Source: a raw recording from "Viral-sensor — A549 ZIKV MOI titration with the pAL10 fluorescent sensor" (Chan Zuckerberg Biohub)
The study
Live A549 human lung adenocarcinoma cells carrying the pAL10 fluorescent Zika-virus sensor were filmed on a Dragonfly confocal. There is one uninfected control well (03) and a titration of Zika virus at MOI 5, 1 and 0.2 (wells 04, 05, 06), 16 fields per condition. The collection is part of a viral-sensor timelapse effort; this field was not chosen for what it shows and may be uneventful.

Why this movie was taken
It is one of the MOI 1 fields. Left panel: pAL10 fluorescence (white). Right panel: label-free phase of the same field, one plane. From general knowledge, not the record, flavivirus sensors of this kind are anchored in the endoplasmic reticulum and move into the nucleus once the viral protease cuts them. 100 frames, 30 min apart, 0 to 49.5 h after the first frame; time since infection is not recorded. 0.412 µm per pixel. Fluorescence is a projection that may not span the cells' whole depth, at gamma 0.7 and fixed contrast; the brightest parts can saturate. Bleaching, drift and focus are uncorrected. Fields of one well may overlap.

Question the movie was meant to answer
Do the sensor's distribution and brightness, and the cells' appearance, change over time at MOI 1, and if so in which cells and when?

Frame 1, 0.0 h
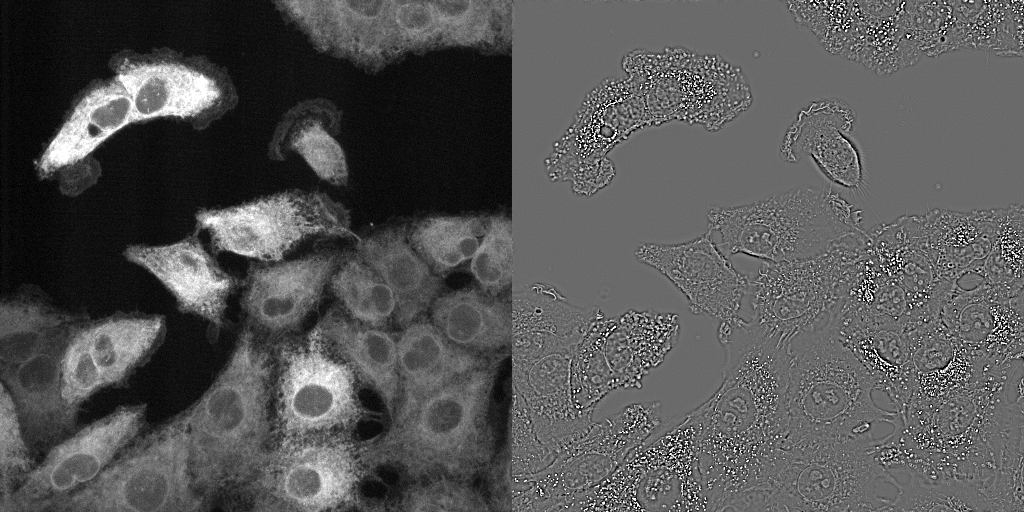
These are A549 lung epithelial cells, a standard host for Zika virus, each acting as its own infection reporter. Zika's genome is translated at the ER into one polyprotein, which the viral NS2B-NS3 protease cuts on the ER's cytosolic face. Sensors of this kind are tethered to that membrane, so cleavage should release the fluorescent part to enter the nucleus. At MOI 1, Poisson statistics predict that about a third of cells escape the initial inoculum, so responses should be staggered, with later spread possible.

At this point the sensor is mostly uncleaved: pAL10 fills a reticular cytoplasm, outlines the nuclear envelope in the bright joined pair, and leaves most nuclei darker. The fine bright marks inside that pair's nuclei are probably envelope folds. Two cells at the gap show weaker nuclear exclusion, which could be ER above or below the nucleus in the projection or early cleavage; one frame cannot decide. Expression differs widely between neighbours, so each cell needs its own baseline.

The cells look healthy: spread, granule-rich and partly confluent. Those at free edges extend thin lamellae where sensor is sparse, as expected where ER thins out, and the lone crescent-fronted cell trails retraction fibres, suggesting migration.

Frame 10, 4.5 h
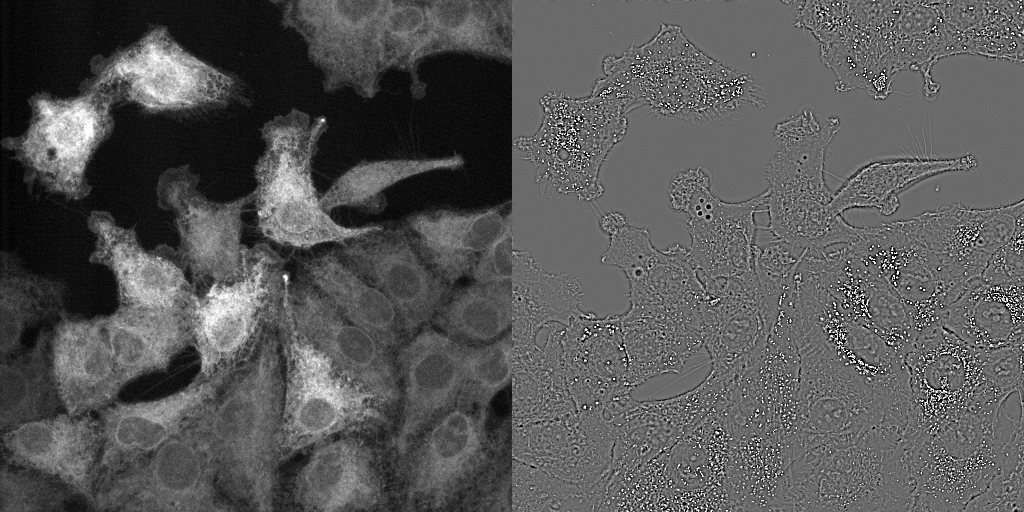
The cells are mainly migrating, remodelling and beginning to divide, with no convincing protease response yet. Those at the gap move into open space by extending and retracting arms within an hour or less, probably through cycles of actin-driven protrusion and actomyosin contraction. The crescent-fronted cell becomes multipronged, then spindle-shaped, and the bright pair pulls apart to a thin tether by 2–3 h before touching again.

pAL10 still marks reticular ER and nuclear rims. The bright pair's nuclei now look filled, but its left cell had a dark nucleus when compact at 1.5–2 h, so changing ER overlap in the projection explains this better than irreversible cleavage. Both gap cells likewise regain darker, rimmed nuclei at times, weakening the earlier suggestion of early cleavage.

A cell at the lower right of the sheet divides: at 0.5 h it has rounded amid retraction fibres around a dark bar that excludes sensor, probably its aligned chromosomes, by 1 h it is two small bodies with bright sensor patches, and by 2 h both daughters have respread with rimmed, darker nuclei. Mitosis therefore redistributes pAL10 without viral protease, and ER-bound sensor is excluded from the new nuclei within about an hour.

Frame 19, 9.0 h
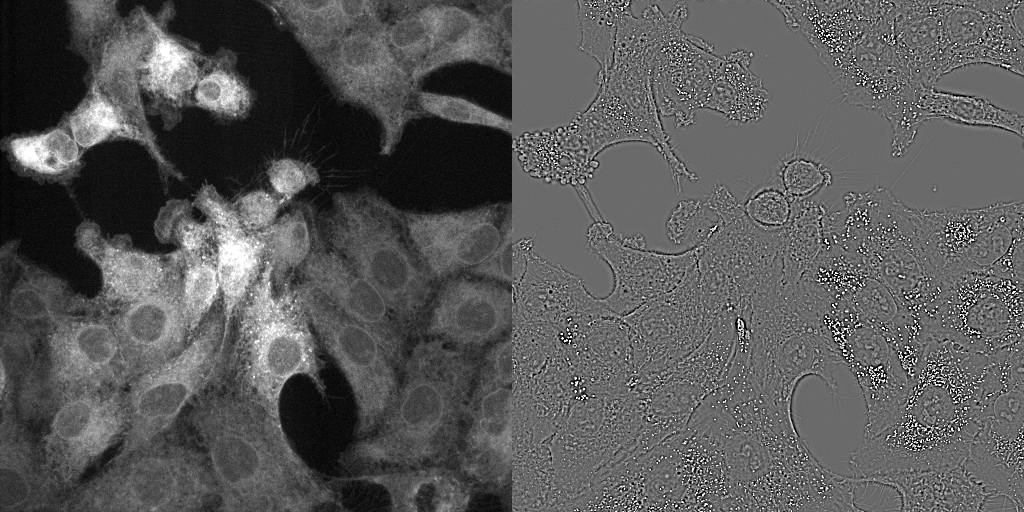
The free-edge cells pass through a cluster of divisions, which explains the interval's biggest sensor changes without viral protease. The spindle cell has become two small round cells by 7 h. A bright sheet cell rounds at 7 h, is two cells at 7.5 h and respreads by 8 h; both members of the bright pair also divide, by 7.5 and 8 h. Fine retraction fibres surround the rounded cells, probably marking where they had been spread. The other bright gap cell rounds at 8.5 h, and two round cells in its place at 9 h are its daughters.

Rounding thickens the cell and mitosis opens the nuclear envelope, so pAL10 briefly brightens and loses its nuclear contrast. At least one daughter of the right pair cell has a rimmed, darker nucleus again by 9 h, as expected for uncleaved, ER-bound sensor.

A dimmer cell that entered the gap with an indistinct nucleus at 4.5 h elongates toward the pair and shows a clearly dark nucleus at 7–8 h, so ER overlap rather than cleavage had hidden it. Sheet nuclei stay dark too.

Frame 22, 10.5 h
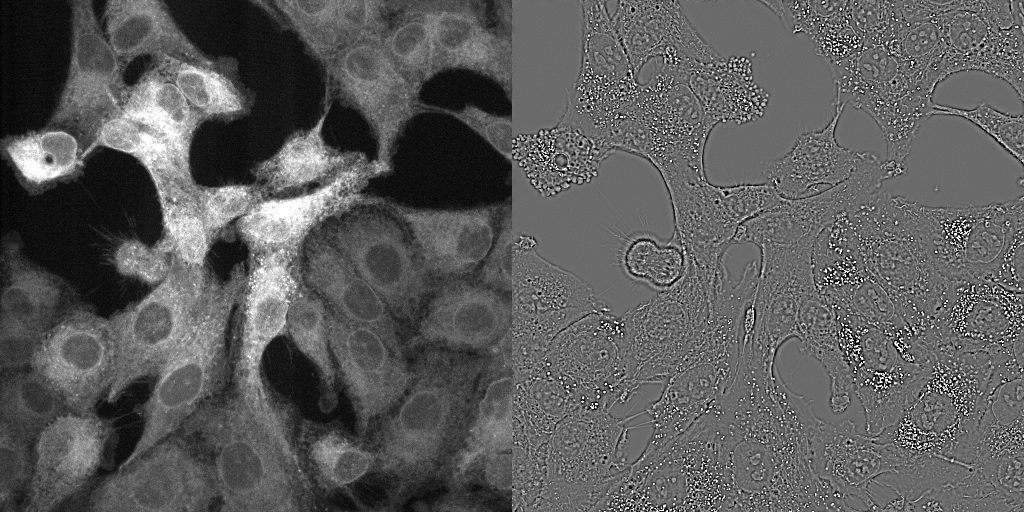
The gap cells are leaving mitosis and using their recovered motility to bridge open space. The two round daughters flatten by 9.5 h; the outer one polarises, touches the opposite sheet by 10 h, then broadens while still tethered to it. A bright neighbour's arm reaches that sheet by 10.5 h, and the upper-left cluster joins the main sheet through a process that widens into a broad bridge, probably by actin-driven spreading and new adhesions.

The bright pair's daughters again show rimmed, darker nuclei, supporting ER-bound sensor and reversible mitotic mixing rather than cleavage. The gap daughters' nuclei remain less distinct, which still fits thick, ER-rich cells.

Another edge cell pulls in at 10 h, leaving retraction fibres, and is bilobed at 10.5 h, probably in cytokinesis. The leftmost bright cell, a daughter of the pair's left member, has a round sensor-free spot beside its nucleus. Its mother carried such a spot at 0 h, so this is probably a long-lived vacuole or droplet rather than a late effect of infection. Its blister-like margin fades and returns, so that does not indicate viral damage either. Most sheet nuclei stay dark.

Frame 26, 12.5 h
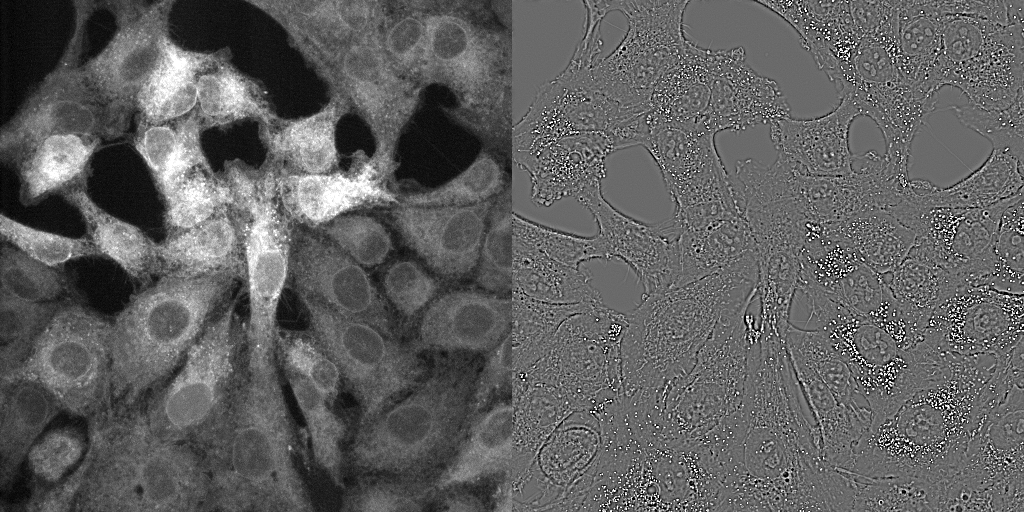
The cells are still proliferating and closing open space, with no clear protease response. The bilobed edge cell completes division: two daughters are evident at 11 h. The outer one stretches into a spindle and the inner one flattens against the sheet, confirming the cytokinesis suspected earlier. A dim sheet cell shows a dark bar at 11.5 h, probably aligned chromosomes excluding pAL10, then becomes two small cells by 12 h. Another cell at the sheet's lower left has pulled in by 12.5 h, perhaps entering mitosis.

The central bright cell sends a narrow arm into the gap that fans out by 12.5 h, while a gap cell joins the upper cluster. Neighbouring spreading thus reduces the opening to small holes.

pAL10 still outlines most nuclei, including that of the outer daughter. One elongated lower sheet cell has a smoothly filled nucleus about as bright as its cytoplasm; it needs following, since ER overlap remains possible. The leftmost cell loses its blister-like edge. Its sensor-free spot stays faintly visible at 12.5 h, partly veiled by bright ER as the cell thickens, so the vacuole persists rather than disappearing.

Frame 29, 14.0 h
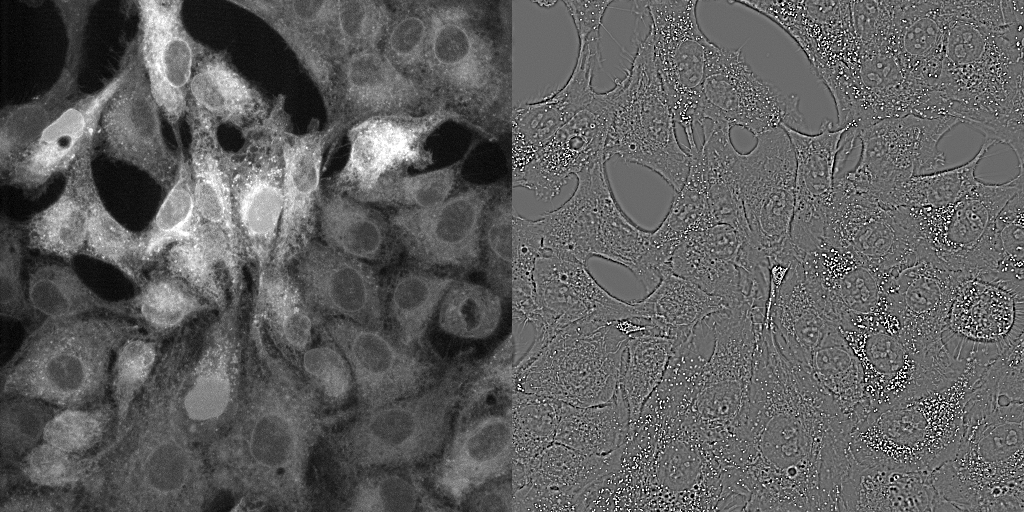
The first convincing candidates for viral protease cleavage appear, in three interphase cells. In the elongated lower sheet cell flagged earlier, the smoothly filled nucleus now outshines its cytoplasm. The central bright cell's nucleus was slightly darker and rimmed at 12.5 h, then fills evenly by 13.5–14 h as the cell advances into the gap; the leftmost cell's nucleus also becomes smooth and bright. None has just rounded for mitosis, and this texture lacks the reticulation expected from overlying ER, so pAL10 has probably been released and imported. Neighbours keep rimmed, darker nuclei, matching staggered infection.

The leftmost cell's round sensor-free spot sharpens again by 13.5 h and now dents the filling nucleus. It has been in this lineage since 0 h, long before any filling, so it is probably a pre-existing vacuole and not a product of viral ER remodelling.

Division continues: the lower-left cell is two by 13 h, while a previously dark-nucleus sheet cell rounds at 13 h, splits by 13.5 h and respreads. Another rounds at 14 h around a sensor-excluding zone, probably chromosomes.

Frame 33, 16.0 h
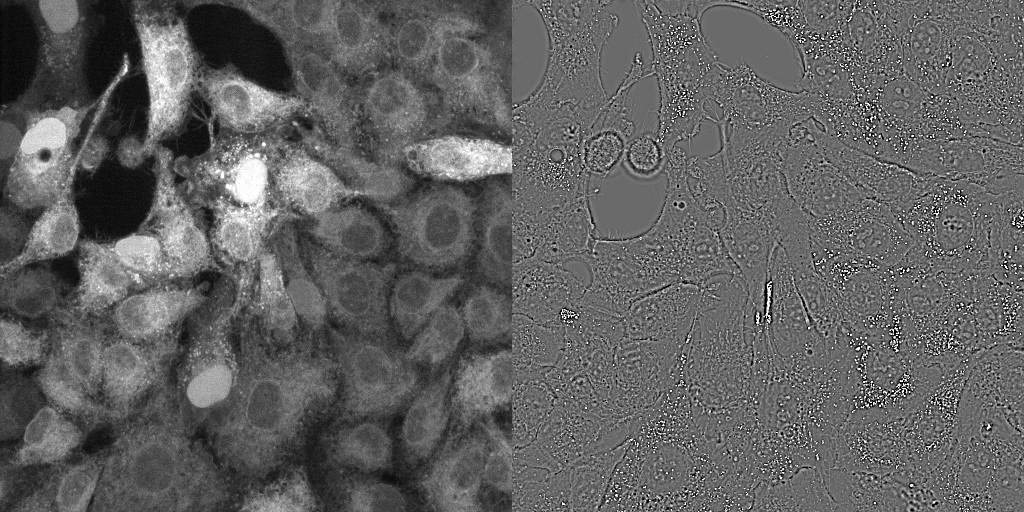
The protease response is strengthening and gaining cells. pAL10 keeps accumulating in the three candidate nuclei; none returns to a dark, rimmed state, which supports sustained cleavage and import over changing ER overlap. The lower elongated cell's cytoplasm is now much dimmer than its nucleus, as expected if the ER-bound pool is being used up.

A fourth cell, at the lower edge of the gap, still has a rimmed nucleus at 14.5–15 h, fills by 15.5 h and outshines its cytoplasm by 16 h without rounding. Its switch takes roughly an hour. Low-expressing cells respond too, judged against their own dim baselines: one at the left margin has a nucleus that evens out by 14.5–15 h, two right of the central cluster have smooth nuclei brighter than their cytoplasm by 16 h, and one moves in at the upper left with its nucleus already filled.

The central cell's nucleus becomes smaller and very bright while sensor-rich puncta gather around it. Compaction may concentrate the signal; the puncta could be aggregates, lysosomes or remodelled ER, so impending death is only a possibility.

Uncleaved cells continue cycling: the dim gap cell has a dark nucleus at 15 h, retracts, and becomes two round cells by 16 h, reopening space. Most sheet nuclei remain dark.

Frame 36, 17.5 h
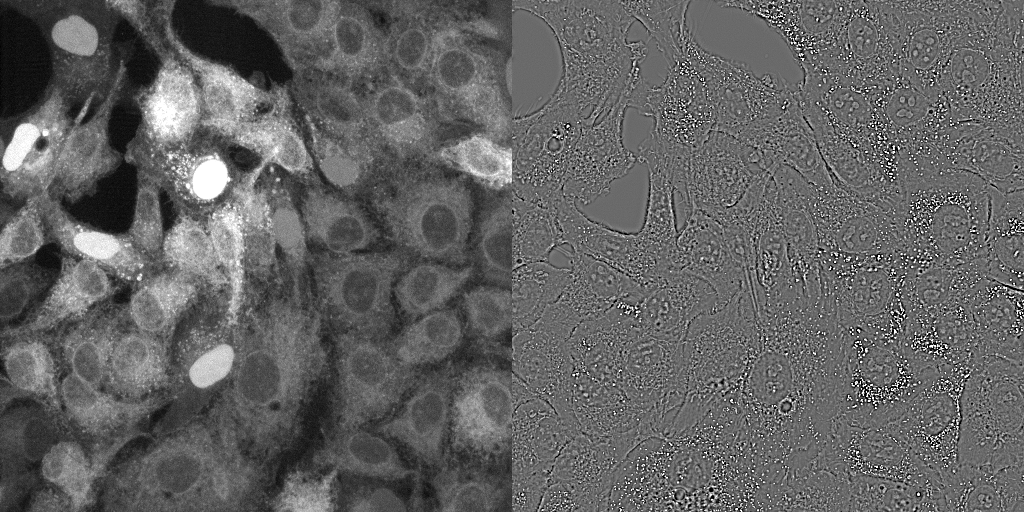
Protease cleavage now looks sustained, and the first responders are running down their ER-bound pAL10. The central cell goes furthest: its reticular cytoplasmic signal has largely dimmed, leaving bright puncta beside a rounded, saturated nucleus. The lower gap-edge cell follows, its nucleus brightening while puncta trail behind it, so the puncta probably accompany the response; whether they are aggregates, lysosomes or remodelled ER remains open. The central cell stays attached without blebbing, so imminent death lacks support.

The low-expressing responders keep smooth nuclei brighter than their cytoplasm, and the upper-left one shows fine puncta too. Low sensor load therefore still gives a readable switch, because the nucleus-to-cytoplasm contrast matters more than absolute brightness.

The dim gap cell's daughters respread by 16.5 h and help close the opening; the left one regains a darker, rimmed nucleus, fitting uncleaved sensor. The bright upper cell contracts at 17.5 h, possibly before mitosis. Most sheet nuclei remain dark.

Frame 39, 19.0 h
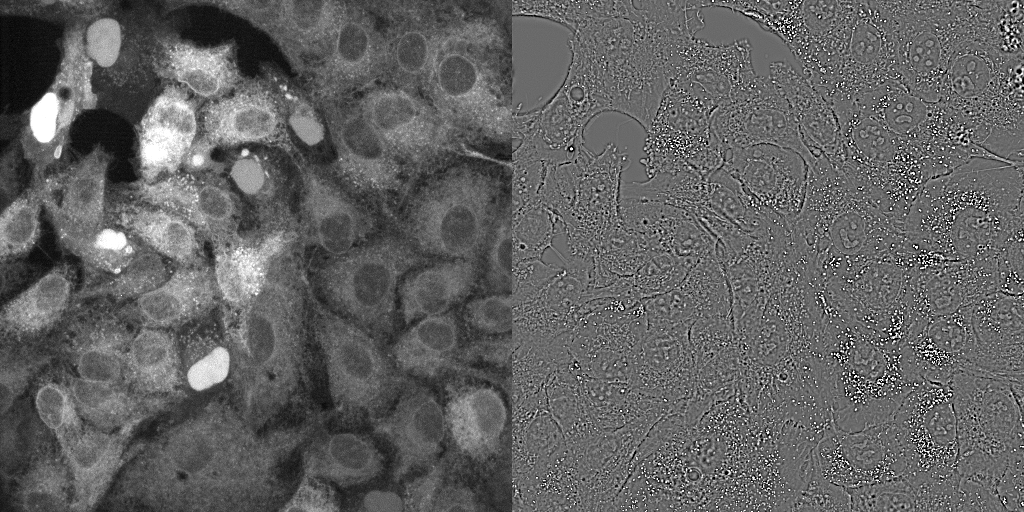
The strongest protease responder rounds up and releases its nuclear pAL10, most probably by entering mitosis. By 18 h the central cell has pulled in, leaving retraction fibres across the gap, and a moderate signal fills its whole body, which is dotted with puncta. At 18.5 h it is round, smooth-edged and refractile in phase, without rough fragments. Uncleaved cells rounded the same way before dividing, and opening of the nuclear envelope would let imported sensor spread through the cell. The rounded cell then drops out of the fluorescence, probably by rising beyond the imaged depth, and at 19 h only small bright bodies mark the site. They could be re-forming nuclei; nuclear rupture and death remain possible. Neighbours move into its place.

The lower gap-edge responder's nucleus kinks by 18.5 h and is smaller and lobed at 19 h, suggesting squeezing or condensation. In other work, Zika gathers ER into perinuclear replication compartments [PMC10754076], which might also press on a nucleus.

The leftmost, lower elongated and low-expressing responders keep filled nuclei, so cleavage persists without visible collapse. The bright upper cell retains a rimmed nucleus and has not divided, weakening my premitotic reading.

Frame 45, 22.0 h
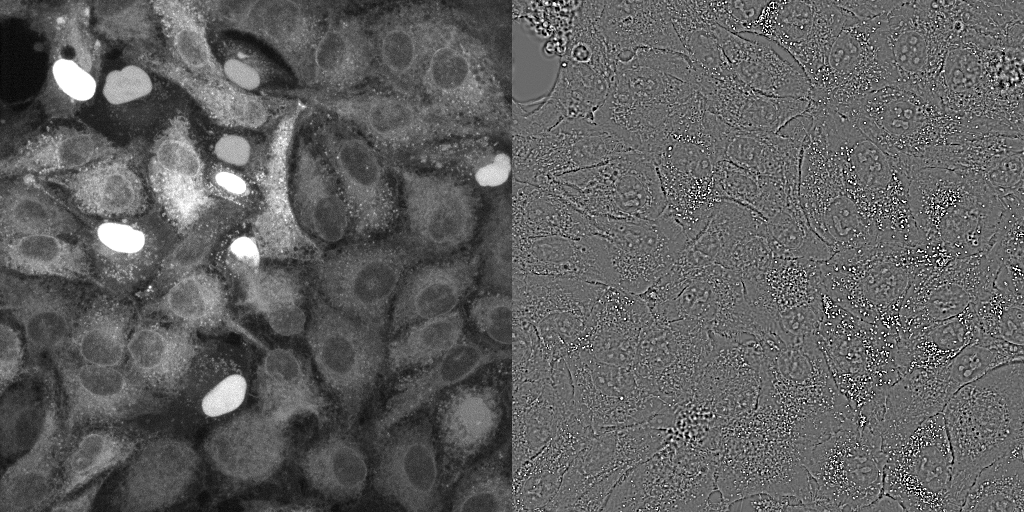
The strongest responder has divided. Two compact nuclei rich in pAL10 are present where it rounded by 19.5 h, then enlarge by 20.5 h within puncta-bearing cytoplasm like the mother's. Envelope breakdown would have released the cleaved sensor, and the daughters re-imported it within about an hour of the round stage. Here, then, protease activity does not prevent mitosis, and positive cells can multiply without new infection.

The lower gap-edge responder's nucleus regains a smooth, saturated oval shape, while the lower elongated cell's nucleus repeatedly indents and recovers. That favours reversible squeezing over condensation.

Cleavage gains another cell: the lower-right bright cell keeps a darker, rimmed nucleus until about 19.5 h, which fills evenly by 20.5 h without rounding and stays filled. A responder that enters from the right-hand side is an arrival and not a switch here.

Uncleaved cells also keep cycling: two large lower sheet cells develop irregular sensor-excluding zones, probably chromosomes, at 20.5 and 21.5 h, and each becomes a pair half an hour later. Most neighbours remain rimmed and dark.

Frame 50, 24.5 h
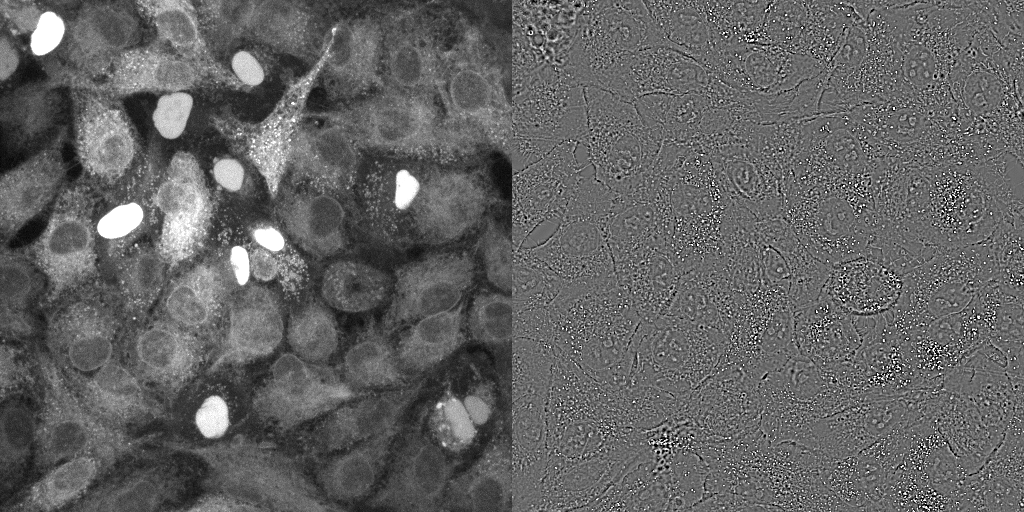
The infected lineage is growing by division. The lower-right candidate rounds at 22.5 h, forms two bodies by 23 h, and by 24.5 h has two adjoining, smoothly filled nuclei brighter than most of their cytoplasm. Mitosis mixes pAL10, but its filled nucleus before rounding and bright daughter nuclei afterwards make protease cleavage likely. A low sheet cell is a useful contrast: it shows a dark bar at 23 h, probably aligned chromosomes, yet its daughters regain nuclei darker than their cytoplasm by 24 h. Another sheet cell has rounded at 24.5 h, perhaps entering mitosis.

Established responders stay positive. The central pair's nuclei remain saturated and move closer together, while the right-hand immigrant pushes into the sheet with an indented, bright nucleus. Another nucleus enters at the left edge, so it is not a local switch.

The bright upper elongated cell pulls into a tailed triangle and gains conspicuous puncta without a clearly filled nucleus. That weakens my link between puncta and cleavage; high sensor load or stress could also produce them. Most neighbours stay dark-nucleated, with no obvious wave of spread.

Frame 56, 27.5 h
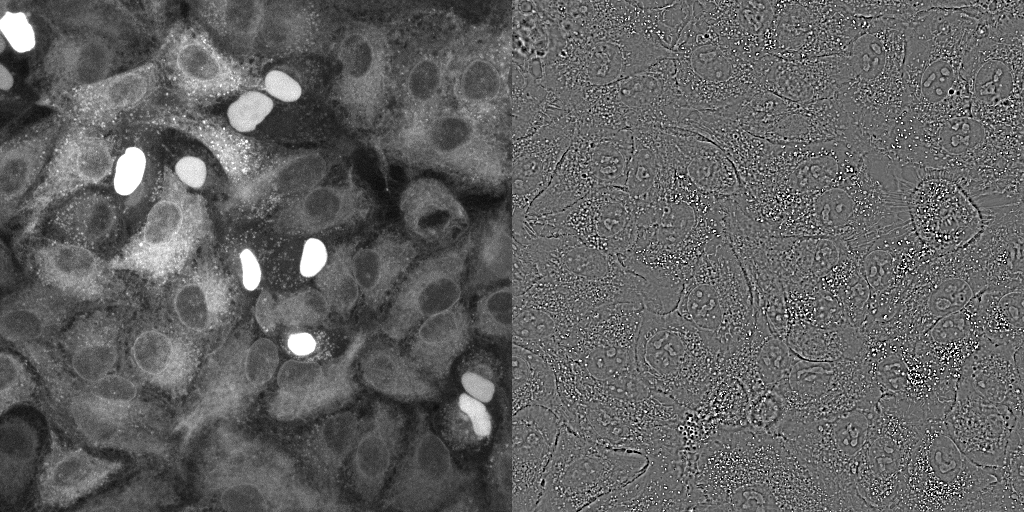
A second established responder now probably enters mitosis. The lower elongated cell still has its bright nucleus at 25 h, but by 25.5 h a much dimmer, smooth pAL10 signal fills its spread body. Summed over that larger area the signal is no less than the nucleus held at 24.5 h, as expected if the envelope opens and sensor redistributes rather than leaks away. By 26–27 h the signal has gone from the projection while phase shows the cell rounding into a smooth, refractile sphere, and smaller rounded bodies lie there at 27.5 h. The earlier dividing responder also dimmed as it rounded, so the cell has probably risen beyond the imaged depth; death is not excluded, since no bright daughters are visible yet.

Cleavage persists elsewhere. The lower-right lineage strengthens: one daughter's nucleus brightens, becomes indented and outshines its formerly bright cytoplasm, supporting continued import. The central pair separates, and one nucleus becomes temporarily compact and lobed, then smoother, while the right-hand immigrant migrates in beside them.

The sheet cell rounded at 24.5 h becomes two, with dark nuclei later; another rounds at 27.5 h around a dark bar, probably chromosomes. The puncta-rich upper cell respreads without nuclear filling, favouring reversible contraction. I see no clear new switches.

